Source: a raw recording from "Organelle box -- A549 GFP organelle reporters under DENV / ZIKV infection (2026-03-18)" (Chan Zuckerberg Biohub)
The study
Live A549 human lung adenocarcinoma cells, each well carrying one GFP-tagged organelle marker, were imaged in 3D on a spinning-disk confocal under dengue infection, Zika infection or no infection (two uninfected wells).

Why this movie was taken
It is one field of uninfected control well A4, from a collection made so that organelle markers can be compared between infected and uninfected wells; nobody chose it for what it shows. Left: GFP-tagged ATG101, a marker for autophagosome formation sites, as a maximum projection that may not span the cells' whole depth, reduced in size and shown with gamma 0.7 and fixed contrast; the brightest parts can saturate. Right: label-free phase reconstructed from brightfield, one plane only. Scale 0.353 µm per pixel. There are only 4 frames, at 0, 6, 12 and 18 h after the first; filming began a few hours after virus was added to the infected wells. Cells can move, divide or detach unseen between frames. Bleaching, drift and focus are not corrected. Fields of one well may overlap and are not independent replicates.

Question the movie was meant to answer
How do the ATG101 signal and the shape, number and position of uninfected cells compare across the four time points, as a reference for the infected wells?

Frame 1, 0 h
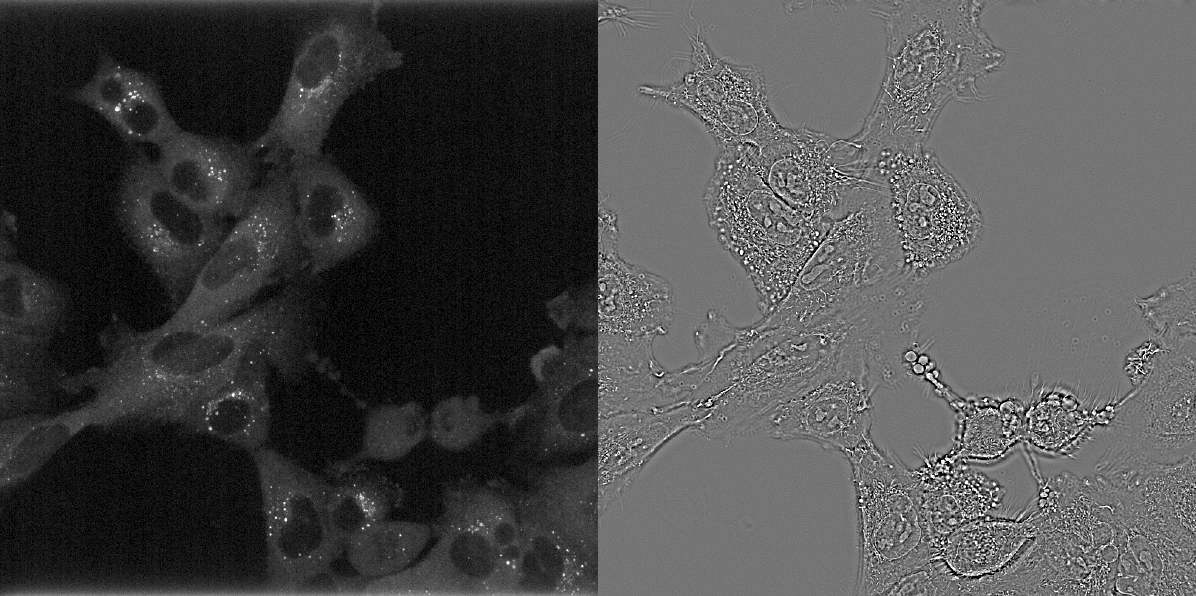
These A549 lung carcinoma cells carry GFP on ATG101, a subunit of the ULK1 complex. From other work, ATG101 pairs with and stabilises ATG13, and the complex, with FIP200, stays largely dispersed in the cytosol while mTORC1 is active. Starvation or stress gathers it at ER-associated sites where phagophores begin, and it leaves as autophagosomes mature. Dengue and Zika both remodel ER and engage autophagy, so this uninfected field shows how the marker and cells behave without virus.

At this first time point most ATG101 is dispersed through the cytoplasm and largely excluded from nuclei, as expected of a mainly cytosolic pool. Puncta vary from cell to cell: some cells hold bright clusters beside the nucleus, while the elongated cells have mostly small, scattered ones. The dimmer puncta may be initiation sites of basal autophagy; the largest, brightest ones could instead be autofluorescent lysosomal material or tag aggregates, which one channel cannot separate.

The cells form a loose, subconfluent network, spread and granular, with open substrate to move into. Two rounded neighbours with thin retraction fibres and almost no puncta are probably sisters finishing division, though their blebbed edges leave stress possible. One cell at the colony's edge appears to have two nuclei of unequal size.

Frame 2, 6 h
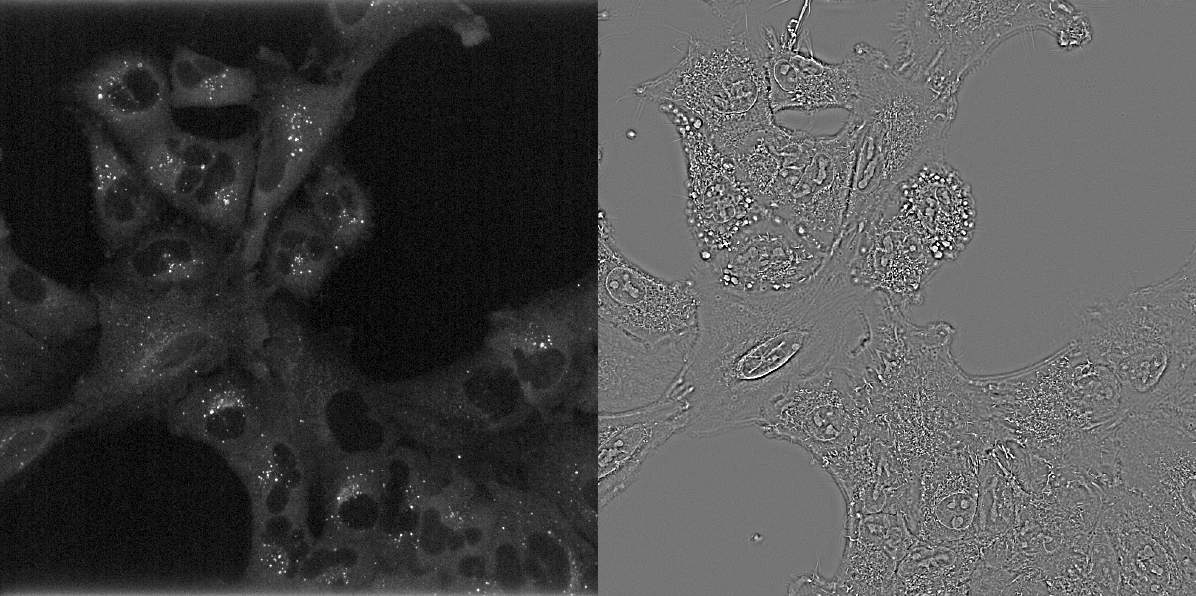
The uninfected cells spread, moved and packed together over these 6 h, raising the covered share of the field from about 60% to 69%, and the lower colony is now almost a continuous sheet bordering the remaining open substrate. Where the rounded pair sat there are now flat cells and no rounded ones. That fits daughters respreading after mitosis and weakens the stress reading, although detachment and replacement by neighbours could have gone unseen. In the upper group more nuclei are crowded together, and two granular cells lie where one had been, through division or migration. Large refractile vesicles have become more conspicuous there, with about twice as many bright ones along the outer margins and in the edge cells. They may be lipid droplets, lamellar bodies or swollen endosomes; extra cells and the single phase plane could contribute.

ATG101 keeps its balance: mostly dispersed, with bright puncta clustered beside nuclei, often in a nuclear indentation, while the broad, flat cell has only fine scattered ones. Brighter puncta stay at about 8 to 9 per 1000 µm² of cell area, which suggests autophagy initiation stays near basal, though 6 h sampling would miss short-lived sites. Several cells show lobed or multiple nuclear profiles, perhaps from failed cytokinesis or irregular nuclei, a background feature that should not be attributed to virus in infected wells.

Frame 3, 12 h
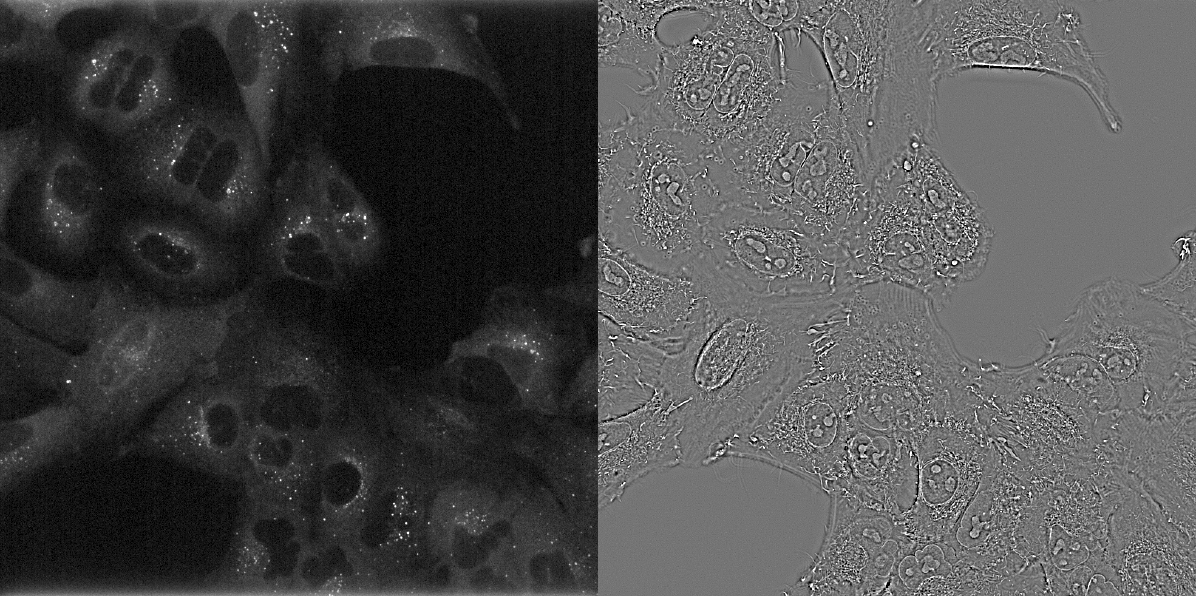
The uninfected cells kept spreading and closing gaps, and now cover about 78% of the field. In the upper group, cells flattened over the substrate on their outer side and into the hole between neighbours. The granular cells at the free edge are broader, with a narrow, smooth lamella toward the open substrate. They remain granular, but large refractile vesicles here and in the outer upper cells have fallen to about a third of their 6 h number, whether through clearance, secretion, dispersal during flattening or the single phase plane. A cell at the top margin sends a long, thin process over substrate that was bare at 6 h. It is therefore probably an advancing protrusion rather than a retraction fibre, which would mark ground a cell had left.

ATG101 stays mostly dispersed. It looks strongest around nuclei and faint in the flattened margins, as expected if thin cytoplasm holds less of the pool. Puncta still gather beside nuclei, at about 9 per 1000 µm² of cell area as before. Nothing suggests widespread induction of autophagy as the cells crowd.

The uppermost cell again shows two closely apposed nuclei, and the outer edge cell still shows two nuclear profiles, which favours stable binucleation over division in progress. A second upper pair has puncta on opposite outer flanks, so it could equally be two tightly joined neighbours. No rounded mitotic cell is visible at this time point.

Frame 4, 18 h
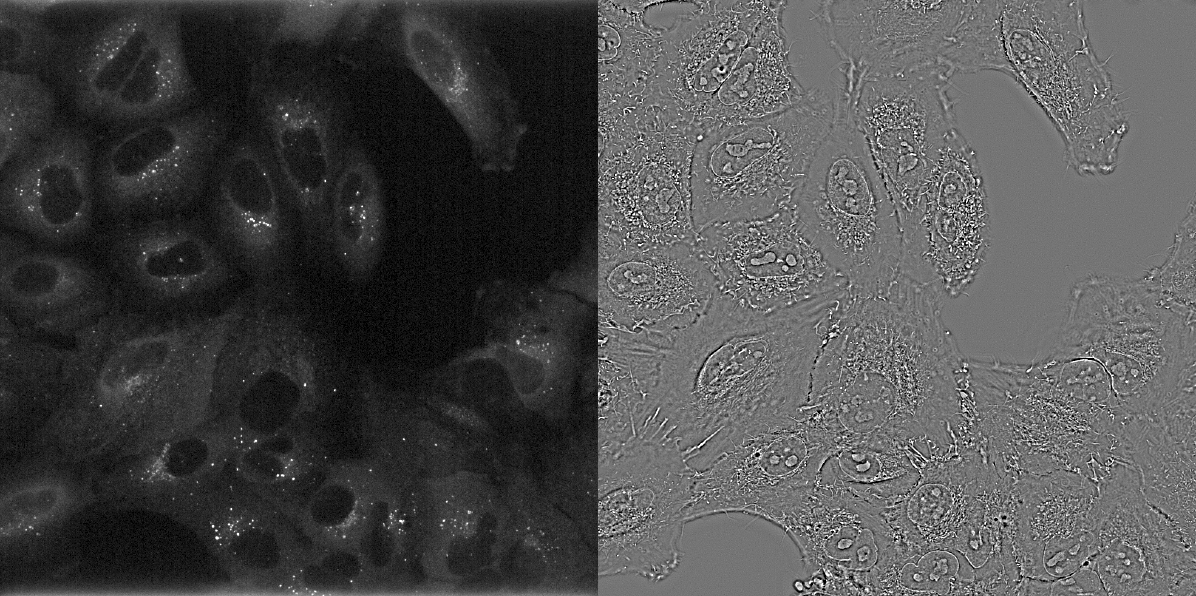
The uninfected cells kept migrating and spreading without a clear change in ATG101, and now cover about 85% of the field. At the top margin, the cell with the thin process has turned and shifted its nucleus toward it, and the process has widened into a broad, ruffled front roughly 15 µm further onto open substrate, as in a cell migrating along its own protrusion. Both openings narrowed: the lower one lost about two thirds of its area within the field and the larger one about a fifth, as neighbours moved in. Beside the larger opening the cells have slimmer, elongated bodies, and the outermost has lost most of its lamella. The upper group has not broken apart, however, because thin, flat cytoplasm, too thin to show much ATG101, still fills most of the space between these bodies.

Single-nucleus cells now occupy the area of the second upper pair, which favours adjoining neighbours over one binucleate cell. The uppermost pair persists, as do the two nuclear profiles in the outermost edge cell.

ATG101 remains mostly cytosolic, with juxtanuclear puncta at about 8 per 1000 µm² of cell area. One cell in the lower colony, recognisable by its nucleus and place beside the lower opening, has carried a dense juxtanuclear cluster at all four times, now fan-shaped. In other work, puncta of ATG13, the partner of ATG101, last only about 3 min [PMC7138195], so if these are initiation sites, the perinuclear domain lasts while individual puncta turn over; aggregates or lysosomal material could simply persist. This reference shows cell-to-cell variation and rearrangement without obvious field-wide autophagy induction.

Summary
ATG101 belongs to the ULK1 complex. From other work, this complex stays mostly cytosolic in fed cells and gathers at ER-associated sites when autophagosomes form. In these uninfected A549 cells the marker remained largely dispersed and low in most nuclei at all four times, with puncta commonly beside nuclei. At 0 h the cells formed a loose network, including a rounded pair that was probably finishing division. By 6 h the pair was gone, flat cells occupied its area, the lower colony was nearly a continuous sheet, and large refractile vesicles had become more conspicuous in the outer upper cells. By 12 h most of those vesicles were no longer visible, cells had flattened into the gaps, and a cell at the top margin had extended a thin process over bare substrate. By 18 h that cell had advanced along its process behind a broad front, and both openings had narrowed. Cells near the larger gap had slimmer bodies but stayed joined by thin cytoplasm. Cell cover rose throughout, from about 60% to 69, 78 and 85% of the field, without an obvious field-wide shift of ATG101 into puncta.

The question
Largely answered for this field. All four frames show the same ATG101 pattern: a diffuse cytoplasmic pool plus puncta that vary widely between cells. Brighter puncta stayed at about 8 to 9 per 1000 µm² of cell area, and three other uninfected fields gave about 8 to 11. Differences within that range cannot be read as biology, because bleaching, focus, saturation and projection depth are uncontrolled. Shape and position changed clearly: spreading and packing from 0 to 6 h, flattening by 12 h, and continued migration and gap closure to 18 h. Nuclei in the field appear more numerous after 0 h, but division cannot be separated from cells entering the field. Six-hour gaps prevent tracking most individuals, and one field cannot represent the well or set a quantitative baseline.

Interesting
1. ATG101 puncta cluster beside nuclei, and one lower cell keeps a dense juxtanuclear cluster at all four times, fan-shaped by 18 h. Puncta of its partner ATG13 last only about 3 min in other work [PMC7138195], so these could be initiation sites renewed near the Golgi and centrosome, or persistent lysosomal autofluorescence or tag aggregates. The clustering is clear; its identity is uncertain. Imaging every few seconds, untagged cells, WIPI2, FIP200, LAMP1 and GM130 staining, and ULK1 inhibition would help separate these.

2. Large refractile vesicles in the outer upper cells and edge cells roughly doubled in number from 0 to 6 h, then fell to about a third of the peak by 12 h and stayed low at 18 h. The vesicles may be lipid droplets, lamellar bodies or endosomes that were consumed, secreted or dispersed; changing cell numbers or the single phase plane could contribute. Confidence is moderate for the change and low for the cause. Lipid and LysoTracker dyes with full phase stacks every few minutes would test this.

3. The uppermost cell probably shows two nuclei at all four times, unequal and apart at 0 h and closely paired afterwards, and the outer edge cell shows two nuclear profiles from 6 to 18 h. This could reflect failed cytokinesis, fusion, lobed nuclei or tightly joined neighbours; one other apparent pair did not persist. Confidence is low to moderate, since identity across 6 h gaps is inferred. Membrane and DNA labels with frequent imaging would decide.

